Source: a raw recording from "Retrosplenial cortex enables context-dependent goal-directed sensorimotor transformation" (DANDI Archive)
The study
Thirsty head-fixed mice learn to lick for water within 1 s of a 3 ms single-whisker deflection, but only while one of two background noises plays (alternating every 20 trials); licking after a 10 ms tone is always rewarded. The authors ask how context changes the flow of cortical activity from sensation to movement.

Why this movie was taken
It is one of many session excerpts, not chosen for its content. Awake mouse PB188, left dorsal cortex through the cleared skull, widefield jRGECO1a (mouse line inferred; brighter means more population calcium, single cells unresolved). No laser silencing is listed. One dF/F panel: anterior right, lateral up, midline along the bottom; top right corner outside the brain. Pixels 27.8 µm, enlarged 2x. Clip 0-29.85 s, 200 frames, 0.15 s apart (15 raw frames averaged). Pink noise (whisker rewarded): whisker deflection 2.9 s, no lick response; no-stimulus trial 17.8 s, first lick about 18.6 s, no water; tone 28.0 s, first lick about 28.4 s, water. Other movements are unlisted. Each pixel's 25th percentile is subtracted; scale -2.7% (black) to +8.9% (white). No haemodynamic, motion or bleaching correction was applied here; blood volume also alters brightness.

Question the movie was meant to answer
Does cortical fluorescence change around the whisker, no-stimulus and tone trials and the licks, and if so where and when?

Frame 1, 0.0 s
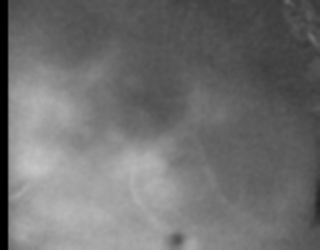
The left dorsal cortex of this awake, thirsty mouse is already active 2.9 s before any stimulus, and unevenly so. Posterior and medial cortex, probably visual and retrosplenial areas plus a more anterior medial patch near limb or trunk sensorimotor cortex, sits roughly 4-6% above its own low baseline, while lateral somatosensory and anterior lateral frontal cortex stays near 1.5-2.5%. Awake cortex is known to fluctuate this way with arousal, posture and self-generated movement, so this is probably spontaneous or movement-related activity; one frame cannot show whether it is rising or fading. Vessel outlines stand out faintly, so blood volume or slight brain motion may contribute.

Spiking opens calcium channels in neurons, and jRGECO1a brightens as it binds the calcium, so each pixel sums many cell bodies, dendrites and axons. In other work, a whisker deflection first excites primary and secondary whisker somatosensory cortex; in trained mice tongue-jaw cortex then dips briefly before whisker and tongue-jaw motor areas rise toward the lick [PMC8285666]. Here pink noise signals that whisker-evoked licks earn water. The trials ahead test whether a deflection without licking, a lick without stimulus and a rewarded tone lick recruit different areas, against this restless background.

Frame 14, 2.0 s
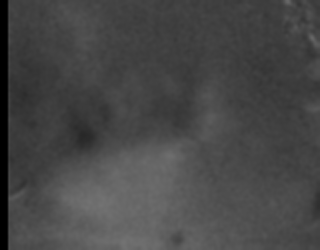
The cortex drops out of its active state before any stimulus, area by area and with abrupt reversals rather than as one even decay. Medial cortex falls first, within 0.3 s. Posterior cortex, probably visual, then shows a separate burst that peaks near 7% at 0.9-1.1 s. At 1.5 s posterior and posteromedial cortex and a somatosensory spot all switch to about -1 to -2% within one 0.15 s step, while a posterior-lateral patch near auditory cortex stays at about 2%. Posterior cortex falls below the display floor (-2.7%) at 1.8 s and is back near baseline by 2.0 s.

Falls and recoveries this fast and local fit changing population spiking, blurred by indicator decay, better than slow blood-volume change alone. Vessel outlines sharpen early and then fade, however, so blood volume or brain motion probably adds to it. Shifting arousal, a blink or an unlisted movement could drive the sequence.

By 2.0 s most cortex, including the lateral somatosensory region, lies near 0-1%, while the posteromedial zone has rebounded to about 2%. The cortex approaching the deflection is quieter but unstable.

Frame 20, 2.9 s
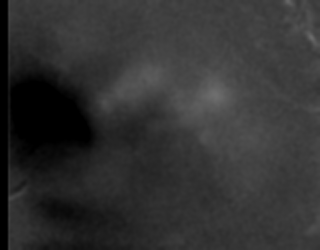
Posterior cortex loses its signal again just before the whisker trial, this time for longer. An oval region, probably primary visual cortex, drops from near its low baseline to below the display floor (under -2.7%) within about 0.15 s, at 2.1 s, and stays there, whereas the drop at 1.8 s had reversed at once; its true depth is hidden. So steep, area-bounded a fall suggests that neurons lost ongoing drive or were inhibited, faster than blood volume usually changes; a blink, altered light or an internal network pause could each cause it. A low signal does not show that spiking stopped.

The posteromedial zone loses its roughly 2% elevation by about 2.3 s, and a strip near the midline, probably retrosplenial, dips to about -2%, recovers and dips again.

Lateral cortex moves the opposite way. Patches, probably in somatosensory cortex, appear from 2.2 s and a more anterior focus, close to tongue-jaw sensory cortex, joins them, reaching about 1-2%. They shift between frames, as whisking, mouth movements or other self-movement might cause. Because they precede the deflection, they cannot be its response; the last frame may include its first moments, but the anterior focus was already bright at 2.7 s.

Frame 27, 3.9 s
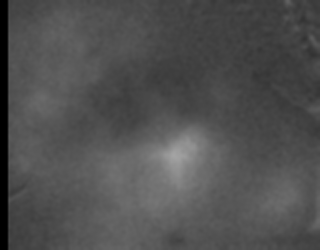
The whisker deflection evokes no clear, separate response in lateral somatosensory cortex at this resolution. Just afterwards the patches there rearrange into an oblique band, but stay near the 1-2% they had reached beforehand, then weaken by 3.6 s. Barrel cortex itself drifts up by less than 1% between 2.9 and 3.3 s, within its usual fluctuation, and secondary whisker cortex stays near baseline. A small, brief sensory response could be hidden in this activity and by averaging over 0.15 s.

Posterior cortex, probably visual, escapes its trough almost as steeply as it fell: still below the display floor at 3.0 s, it nears baseline by 3.3 s and exceeds it by 3.6 s. That speed favours returning neuronal drive over blood volume alone.

By 3.8 s a central-medial focus ignites, probably in limb or trunk sensorimotor cortex, reaching about 5% at 3.9 s as a weaker anterior-medial patch, probably secondary motor cortex, also rises. Coming almost 1 s after the deflection and without a registered lick response, this more likely reflects body movement or an arousal shift than direct whisker input.

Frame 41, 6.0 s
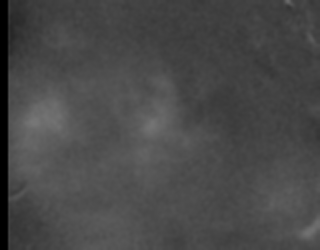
The cortex ends its post-whisker flare and returns to fast, patchy activity with no trial event to explain it. The central-medial sensorimotor focus collapses from about 5% to near baseline by 4.2 s, so it was a brief event rather than a sustained licking or reward state. Posteromedial cortex, probably retrosplenial and medial visual, falls to about -2% at the same time; a compact trough of similar depth opens at 4.4 s beside the visual area, and low signal reaches central cortex by 5.0 s. Meanwhile posterior cortex, probably visual, climbs from 4.5 s to just over 3% at 4.8-5.1 s, largely fades by 5.7 s and partly returns by 6.0 s.

Central somatosensory cortex flickers: small foci reach nearly 3% at 4.4-4.5 s beside dips, change places within a few tenths of a second and leave one elongated focus at 6.0 s. Such opposed, local changes argue against a global blood-volume or lighting shift and fit alternating excitation and suppression, perhaps tied to whisking or posture. Vessel and skull edges sharpen at 5.6-5.7 s, suggesting slight brain motion, so the mouse probably moved then; signal along those edges is unreliable.

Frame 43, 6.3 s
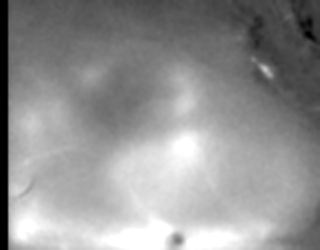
Nearly the whole left dorsal cortex switches into a strongly active state within 0.3 s, 3.4 s after the whisker deflection and with no listed trial event or lick. Medial and central cortex climb together from about 0-1% to 4-5% at 6.2 s, so no origin is resolved. By 6.3 s a compact focus, probably limb sensorimotor cortex, and a midline strip, probably retrosplenial and secondary motor cortex, reach the display ceiling (8.9%), and a separate anterolateral focus close to tongue-jaw sensory cortex reaches nearly 7%. The central focus lies anteromedial to the one at 6.0 s, so a different population probably leads. Posterior cortex, probably visual, rises less, and an island in lateral somatosensory cortex, perhaps including barrel cortex, lags near 2%.

This unevenness and speed favour neuronal recruitment over a light or blood-volume change alone. In other work, movement is accompanied by activity across the whole dorsal cortex [PMC8324299], so the mouse probably moved; the tongue-jaw focus leaves room for mouth movement, since licks outside trials are not listed. Paired bright and dark edges at the frontolateral brain border support brain motion, which may inflate the midline signal.

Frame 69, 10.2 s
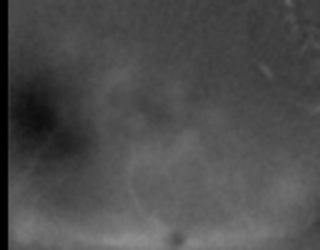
The broad active state proves brief: it contracts onto one central-medial population, probably limb or trunk sensorimotor cortex, then collapses and undershoots. At 6.9 s this zone still reaches nearly 9% while frontal cortex has faded to about 2% and the midline has weakened, and a small focus between auditory and secondary somatosensory cortex also persists. By 7.7 s almost all cortex is near baseline. Neurons representing the moving or touched body part may have stayed engaged longest, though no movement is listed. Troughs then reach the same central-medial population and posteromedial cortex, near -2% at 8.1-8.4 s; suppression after the burst, lost drive or a blood-volume change could each lower the signal.

Areas then take turns. At 8.9 s central-medial cortex recovers to about 2% just as posterior cortex, probably visual, drops from about 2% to below baseline. The posterior trough moves about, touches the display floor at 10.1 s and is already shrinking at 10.2 s, while somatosensory foci flank a dip at 9.6-9.8 s. Recurring without a stimulus, it suggests that the one around 2.9 s was also spontaneous. At 10.2 s medial cortex begins to rise, to 2-3%, without a border-artefact surge, so this is probably renewed activity.

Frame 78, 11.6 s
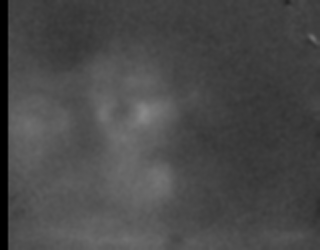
The left dorsal cortex switches into a second broad active state, again with no listed trial event, and repeats much of the 6.3 s sequence. Between 10.2 and 10.5 s, medial and frontal cortex rises to about 4%, with central-medial and more anterolateral foci, probably limb and perhaps face sensorimotor populations, near 6%. The posterior trough fills at the same time, while an island in lateral somatosensory cortex, perhaps barrel cortex, stays near 1%. The mouse probably moved: the frontolateral border and posterior vessels show strong shift artefacts, which make the saturated midline unreliable.

The state persists through 10.8 s, then contracts onto the central-medial population by 11.1 s as frontal cortex fades. This repeat suggests a recurring movement or arousal pattern, with limb or trunk circuits staying engaged longest. Activity then breaks up laterally: by 11.6 s two somatosensory foci of about 2-3% flank a dip, posterior cortex partly recovers to about 2%, and frontal cortex is near baseline.

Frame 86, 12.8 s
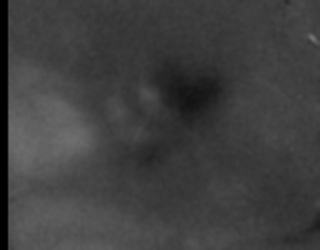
Somatosensory cortex passes from a local burst to a local trough within about 1 s, with no trial event to explain it. The two foci merge into a cluster peaking near 4% at 11.7 s, while the central-medial population, the last remnant of the broad state, fades by 12.0 s. The cluster then thins to a ring around a dip by 12.2 s. Two separate dips appear by 12.6 s, and by 12.8 s one trough of about -2% lies more anteriorly, perhaps in forelimb or face cortex, as a weak focus re-emerges behind it. Neighbouring populations are probably alternating between firing and suppression, as recurrent inhibition or shifting whisker and limb input could cause.

Posterior cortex follows its own course: it weakens by 12.0 s, then regains about 2% across a sharply bordered area, probably primary visual cortex, by 12.6-12.8 s. These opposite changes argue against a global light or blood-volume effect, although a vessel sharpens medially at 12.2-12.3 s, so motion or blood volume may contribute there.

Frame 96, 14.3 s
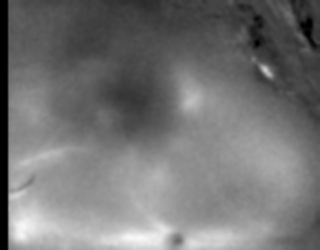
The left dorsal cortex enters a third broad active state, again without a listed trial event, but this time sensorimotor and frontal cortex first drop steeply. The earlier somatosensory trough shifts back and deepens to about -2.4% at 13.4 s, then abruptly fills, so that by 13.5 s foci above 3% flank a mere remnant. By 13.8 s an oblique swath from tongue-jaw sensory into frontal motor cortex lies near -2.5%, while posterior cortex, probably visual, strengthens to about 4%. That opposition argues against dimmer light; coupled sensorimotor areas probably lost shared drive or were inhibited together.

An anterior population, probably within or next to tongue-jaw sensory cortex, recovers first at 14.0 s. By 14.1 s frontal and medial cortex has jumped to about 3-5%, and at 14.3 s a focus at the tongue-jaw site stands near 6%, while lateral somatosensory cortex stays near 0-1% and posterior activity keeps rising. Border and vessel artefacts show that the brain shifted, so the mouse probably moved, perhaps including its mouth; the near-saturated midline is unreliable. Broad states now recur about every 4 s, fitting repeated movement or arousal bouts, although three cannot establish a rhythm.

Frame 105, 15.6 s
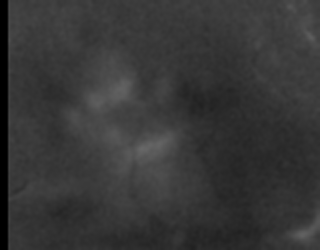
The third broad active state ends as the earlier two did, contracting onto the central-medial population, probably limb or trunk sensorimotor cortex. Frontal cortex falls to about 1% or less and the midline to about 2% by 14.7 s, as the border artefacts vanish, so the brain has probably returned to its resting position. The central-medial focus, however, brightens again from about 3% at 14.6 s to 5% by 14.9 s, with a smaller rise in posteromedial and posterior cortex, while frontal cortex keeps fading. That favours renewed firing over slow indicator decay, perhaps from a continuing or second limb movement or touch feedback; delayed blood flow cannot be excluded.

Activity then breaks up laterally: from 15.2 s smaller foci form at the population's lateral edge as its core fades, and by 15.6 s a loose ring of roughly 2% foci, reaching the formerly quiet lateral somatosensory island, surrounds a weaker centre. Frontal cortex lies near -1%, perhaps reflecting reduced drive after the bout. This third similar sequence strengthens the idea of a repeated behaviour, still 2 s before the no-stimulus trial.

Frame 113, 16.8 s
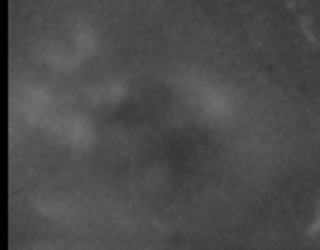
The left dorsal cortex leaves its post-bout state in two steps. First, firing narrows to small somatosensory populations: by 16.1 s the central-medial remnant has faded and two foci flank a dip, the posterior one near 3%. It outlasts its anterior partner, which dims at 16.2 s, briefly returns and gives way to a dip by 16.6 s. Such exchange between neighbours again suggests shifting body or whisker input and local inhibition.

Second, frontal and medial cortex recover from about -1% to slightly above baseline between 16.2 and 16.8 s, while posterior patches, probably visual and lateral association cortex, and an anterior somatosensory band reach about 2% around a central trough. Returning shared drive, perhaps arousal, could lift these areas, but the diffuse part could also be blood volume. Border artefacts do not surge and the central-medial population stays quiet, so this is not another broad bout. The no-stimulus trial, 1 s away, will again begin from an uneven baseline.

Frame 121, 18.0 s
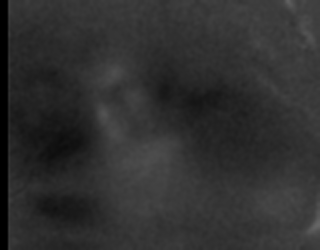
Somatosensory cortex swings from suppression to a strong burst just before the no-stimulus trial. The ring of roughly 2% foci closes around its dip at 17.0 s, then by 17.2 s most of that region drops into a trough near -2%. The trough shifts anteromedially as activity returns behind it: a compact population reaches about 3% at 17.6 s and peaks above 5% at 17.7 s. Such an advancing sequence could be a travelling wave of recruitment and inhibition, or changing whisker and limb input.

With that burst, as the trial begins (17.8 s), central-medial cortex reaches about 4% and an anterior patch near the midline, probably secondary motor cortex, nearly 3%; all have mostly faded by 18.0 s. No stimulus was given, and the activity was already growing at 17.6 s, so it is self-generated. It could belong to preparation for the lick 0.6 s later, but similar central-medial and frontal activity at 3.9 s preceded no listed lick.

Posterior cortex, probably visual, meanwhile falls from 2-3% to about -2%, joined at 18.0 s by posteromedial cortex and by cortex near the tongue-jaw sensory area. Border artefacts do not surge, so motion explains little of this.

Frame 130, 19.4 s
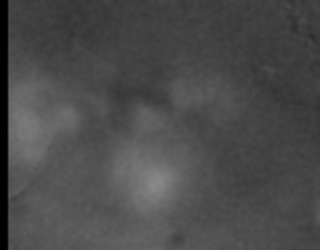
The left dorsal cortex enters a fourth broad active state, and this one coincides with the lick in the no-stimulus trial. Central-medial cortex, probably limb or trunk sensorimotor, reaches about 5% by 18.3 s as the earlier troughs fill. By 18.5 s frontal cortex joins at about 3-4% and posterior cortex at 5-6%, while the lateral somatosensory island stays low. This rise precedes the first registered lick (about 18.6 s), so tongue contact or its feedback cannot start it; preparation, mouth opening or body movement could. Similar states came about every 4 s without a listed lick, but licks outside trials are not listed, so whether licking belongs to all of them is open. Strong border artefacts make the saturated midline unreliable.

Around the lick, a population close to tongue-jaw sensory cortex climbs to about 5% at 18.8 s, fitting tongue or jaw feedback; it outlasts the frontal activity, which fades by 18.9 s, but the same site also lit up at 6.3, 10.5 and 14.3 s. The central-medial population again persists longest, brightening a second time to about 8% at 19.1 s before falling to 3-4% at 19.4 s. No water arrived, so reward is not needed for this aftermath. Posterior cortex, probably visual, re-strengthens to nearly 3%.

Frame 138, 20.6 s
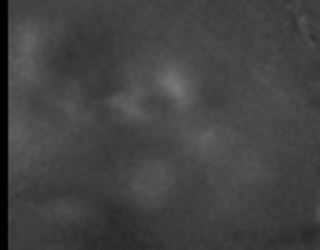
The fourth broad state ends like the earlier three: the central-medial sensorimotor population collapses from about 4% to near baseline by 19.8 s, and firing breaks up laterally. The sequence has now followed one listed, unrewarded lick and three bouts without a listed lick, so the missing water does not explain it; a recurring body, mouth or arousal pattern fits, and unlisted licks cannot be excluded.

A small somatosensory focus strengthens at 19.5 s while its medial neighbour fades, then becomes a posterior cluster just over 3% at 20.0 s. By 20.4 s it has weakened into a partial ring around a dip, and by 20.6 s the anterolateral side dominates at nearly 3%. Neighbouring populations are probably taking turns through local inhibition, a travelling wave or shifting whisker and limb input.

Posterior cortex, probably visual, loses its 2-3% elevation by 19.8 s as a patch at the far posterior-lateral edge, probably lateral visual or association cortex, rises to about 3% and then fades. It lies well behind the auditory area. Central-medial cortex recovers weakly to about 1% from 20.4 s, without a new broad state.

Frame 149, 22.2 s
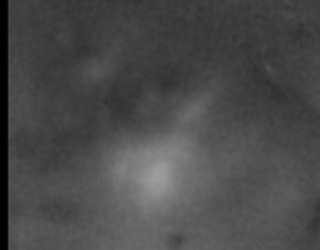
The left dorsal cortex passes through its widest trough yet, then enters a fifth broad active state with no listed trial event. Posterior cortex, probably visual, falls below the display floor by 20.9 s; central-medial and frontal cortex follow by 21.1 s, when nearly half the cortex lies well below baseline, while two somatosensory foci and a patch near auditory cortex stay active. That staggered, selective loss fits withdrawn drive or inhibition better than dimmer light. By 21.3 s frontal cortex has recovered and the somatosensory foci have grown into a lobed population near 4%, perhaps as recurrent excitation recruits neighbours or body input arrives.

At 21.5 s central-medial and frontal cortex is already strongly active, and by 21.6 s posterior cortex has recovered too, while lateral somatosensory cortex stays low. Strong border artefacts suggest that the mouse moved, making the saturated midline unreliable. Activity again contracts onto the central-medial population, probably limb or trunk sensorimotor: near 7% at 21.9-22.1 s, then about 4% at 22.2 s. Troughs have now come within half a second before four of five bouts, in differing areas, perhaps reflecting a pause before movement. This bout came about 3 s after the last, so the spacing is irregular.

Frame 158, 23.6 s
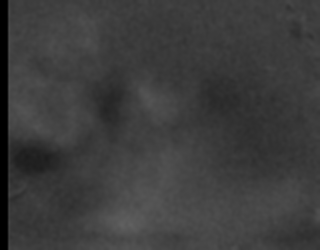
The fifth broad state ends in local suppression that passes from area to area. The central-medial population, probably limb or trunk sensorimotor cortex, weakens to about 3% by 22.5 s as a posterior-lateral patch, probably visual, and an anterior-medial one, probably secondary motor cortex, briefly brighten; all three are mostly gone by 22.6 s.

By 22.8 s troughs near -2% occupy posteromedial cortex, probably retrosplenial and medial visual, and anterior somatosensory cortex. The anterior one then gives way to a trough that overlaps the recently active central-medial population at 23.1 s and fills by 23.4 s. Local inhibition, post-burst fatigue or a travelling wave of reduced drive could cause this; so brief a dip is hard to explain by blood flow alone. A separate posterior trough appears by 23.4 s and outlasts the posteromedial one, which by 23.6 s has become a weak focus.

Border artefacts have subsided, so motion explains little. The tone, over 4 s away, will probably meet yet another cortical state.

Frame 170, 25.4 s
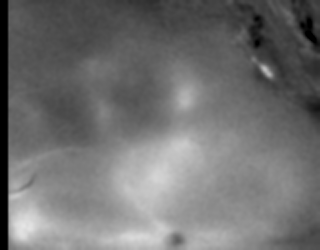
The left dorsal cortex passes through repeated posterior troughs and enters a sixth broad active state, with no listed trial event and 2.6 s before the tone. Posteromedial cortex dips from 24.1 s as an anterior somatosensory population, next to the tongue-jaw sensory area, grows into paired foci near 3% by 24.4 s. Posterior cortex, probably visual, meanwhile flips between low and normal signal: it touches the display floor at 24.3 s, recovers at 24.4 s, falls again, and by 24.8 s a large oval, wider than at 2.9 s, lies below the floor before rebounding to about 1-2% at 24.9 s. A neighbouring somatosensory focus holds at 2-3%, so dimmer light over the whole window cannot explain this; withdrawn drive or inhibition, perhaps around blinks or arousal changes, fits better.

Medial cortex rises by 25.1 s, during one last posterior dip. The central-medial population peaks above 7% at 25.2 s and holds near 7% at 25.4 s, as a compact focus near the tongue-jaw site reaches about 5%; lateral somatosensory cortex stays low. Border and vessel artefacts suggest movement, making the bright midline and posteromedial edge unreliable. As near 21 s, a trough precedes the bout, although not every trough has done so.

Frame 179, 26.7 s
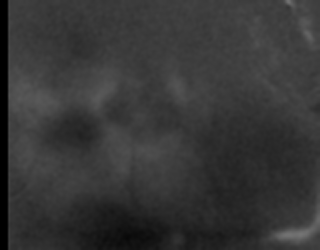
The sixth broad state ends by the familiar route, with activity contracting onto the central-medial population, probably limb or trunk sensorimotor cortex. An anterolateral focus near the tongue-jaw sensory area peaks near 6% at 25.5 s, then weakens to about 3% by 25.8 s as frontal and midline cortex fade. The central-medial population instead brightens from about 6% to the display ceiling (8.9%) at 26.0 s, above its first peak. This late rise comes after the frontolateral artefacts have mostly vanished, so it suggests renewed local firing, perhaps from a continuing movement or touch feedback, rather than motion or indicator decay. At 26.1 s activity spreads laterally, lifting the formerly quiet somatosensory island, which includes barrel cortex, to 3-4%.

The central-medial population then collapses to near baseline by 26.7 s. Posteromedial cortex, probably retrosplenial, falls to about -2%, and frontal cortex and a posterior oval, probably visual, to about -1%. Lost shared drive or inhibition could produce this, with blood volume contributing. A thin bright edge at the anterior midline is probably a vessel or brain shift. The tone, 1.3 s away, now approaches a largely quiet cortex.

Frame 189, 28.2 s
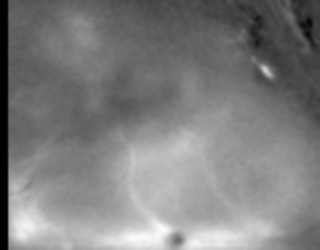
The left dorsal cortex enters a seventh broad active state right after the tone (28.0 s), before the first registered lick at about 28.4 s. The cortex was unsettled beforehand: a central somatosensory trough near -2% formed by 27.4 s, posterior cortex, probably visual, fell to the display floor by 27.8 s, and central-medial sensorimotor cortex rose to about 2%. That early rise cannot be a tone response.

A focus at the auditory area then brightens first, at 28.1 s, while frontal cortex is still quiet. Within the next 0.15 s it reaches nearly 4%, central-medial cortex jumps to about 6% and frontal cortex to about 4%, and the troughs fill. Earlier broad states did not begin with such an auditory focus, so its place and order fit tone-evoked firing, although flares near the same site at 1.7 and 21.3 s came without a tone. The tone may have triggered movement and lick preparation: in other work, pure tones evoke whisker movements and whole-body twitches closely resembling spontaneous ones, with whisking starting within about 0.1 s [PMC13326863]. A chance bout remains possible in one trial. Water or registered tongue contact cannot have started it. Strong border and vessel artefacts indicate brain motion, making the saturated midline unreliable.

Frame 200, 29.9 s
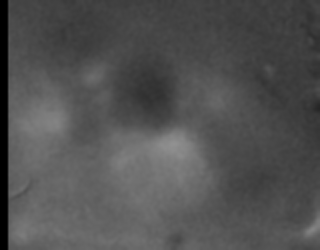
During the first registered lick (about 28.4 s), activity spreads across frontal cortex more strongly and for longer than in the unrewarded lick bout. A continuous sheet from central-medial into anterolateral frontal cortex, probably including tongue-jaw motor areas, reaches about 5% at 28.5-28.8 s. The lateral somatosensory island stays low beside it. Repeated licking, water or a larger body movement could sustain this; strong motion artefacts until about 29.1 s may inflate it. The posterior-lateral focus has faded by 28.5 s, which fits a brief tone response without proving one.

Frontal cortex then fades, while an anterolateral somatosensory focus briefly outlasts it and the central-medial population, probably limb or trunk, rebrightens to nearly 8% at 29.6 s. With artefacts mostly gone, that suggests renewed local firing. By 29.9 s it has fallen to 3-4%, lateral cortex dips below baseline and posterior cortex regains about 2%.

The clip thus links licking to broad frontal and central-medial activity, but similar unlisted bouts prevent assigning it to licking, tone or reward alone.

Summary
The left dorsal cortex of this awake mouse alternates between fast, local activity and brief, broad active states. jRGECO1a reports summed neuronal calcium, so these states probably reflect many areas firing together, with blood volume and brain motion contributing. Early activity fades by about 2 s, and posterior, probably visual, cortex drops into a deep trough at 1.8 s and again from 2.1 to 3.0 s. The whisker deflection (2.9 s) is followed by no distinct barrel-cortex response, though a central-medial focus flares at 3.9 s.

Seven broad states then begin near 6.2, 10.4, 14.1, 18.3, 21.5, 25.1 and 28.2 s. Frontal and medial cortex rise together, a focus near tongue-jaw sensory cortex joins, and a lateral somatosensory island around barrel cortex lags. Most then contract onto a central-medial population, probably limb or trunk sensorimotor cortex, before fading into alternating somatosensory foci and dips. The last state was still fading when the clip ended. Only the fourth and seventh accompany listed licks, but licks outside trials are not listed. Shift artefacts accompany the broad states, suggesting repeated body or mouth movements or arousal bouts. In a calcium-insensitive recording from another mouse, blood, movement or light shifted the whole window by about 2% within 0.3 s, half the largest jumps here, with little local exchange between areas. The foci and troughs are therefore probably neuronal, while part of the broad brightening may not be.

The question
Partly. Fluorescence clearly changes around both licks, but similar states also occur elsewhere. Around the whisker deflection (2.9-3.6 s), lateral somatosensory foci only rearrange near their prior 1-2%; the 3.9 s central-medial flare is late and unattributed. In the no-stimulus trial, a somatosensory burst peaks at 17.7 s, and central-medial, frontal and posterior cortex rise at 18.3-18.5 s, before the 18.6 s lick. After the tone, a focus at the auditory area brightens at 28.1 s, medial and frontal cortex follow at 28.2 s, and frontal activity spreads at 28.5-28.8 s. Another tone trial of this mouse shows the same order, auditory focus first and broad state next, well before its lick, so the seventh state was probably triggered by the tone. Similar states at 6.3, 10.5, 14.3, 21.6 and 25.4 s had no listed event. Single trials, 0.15 s averaging, motion and uncorrected blood signal prevent assigning cause or testing context.

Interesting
1. Broad states recur every 3-4 s, and the central-medial population often peaks twice, with second rises near 14.9, 19.1, 26.0 and 29.3-29.6 s. This could reflect a two-part movement, or movement followed by touch feedback. The recurrence is clear; the movement link is probable and the two-part reading a guess. Video of face, paws and body, aligned to motion- and blood-corrected signal, would test it.

2. Troughs precede six of the seven broad states by 0.3-0.6 s (10.1, 13.8, 18.0, 21.1, 24.8 and 27.8 s), in differing areas, but not the first, and the one near 2.9 s led to none promptly. Withdrawn drive or inhibition may set up the next state. Troughs are common between bouts too, and the link was noticed afterwards, so their role is uncertain. Many bouts, with pupil and eyelid tracking, blood-volume imaging and electrode recordings, could show whether spiking falls and predicts onset.

3. Somatosensory foci and dips trade places within tenths of a second, and an island there lags in broad states. Local inhibition, travelling waves or changing whisker input could explain this. The alternation is fairly certain, its mechanism unknown. Whisker tracking and mapping barrel cortex by passive deflection would help.

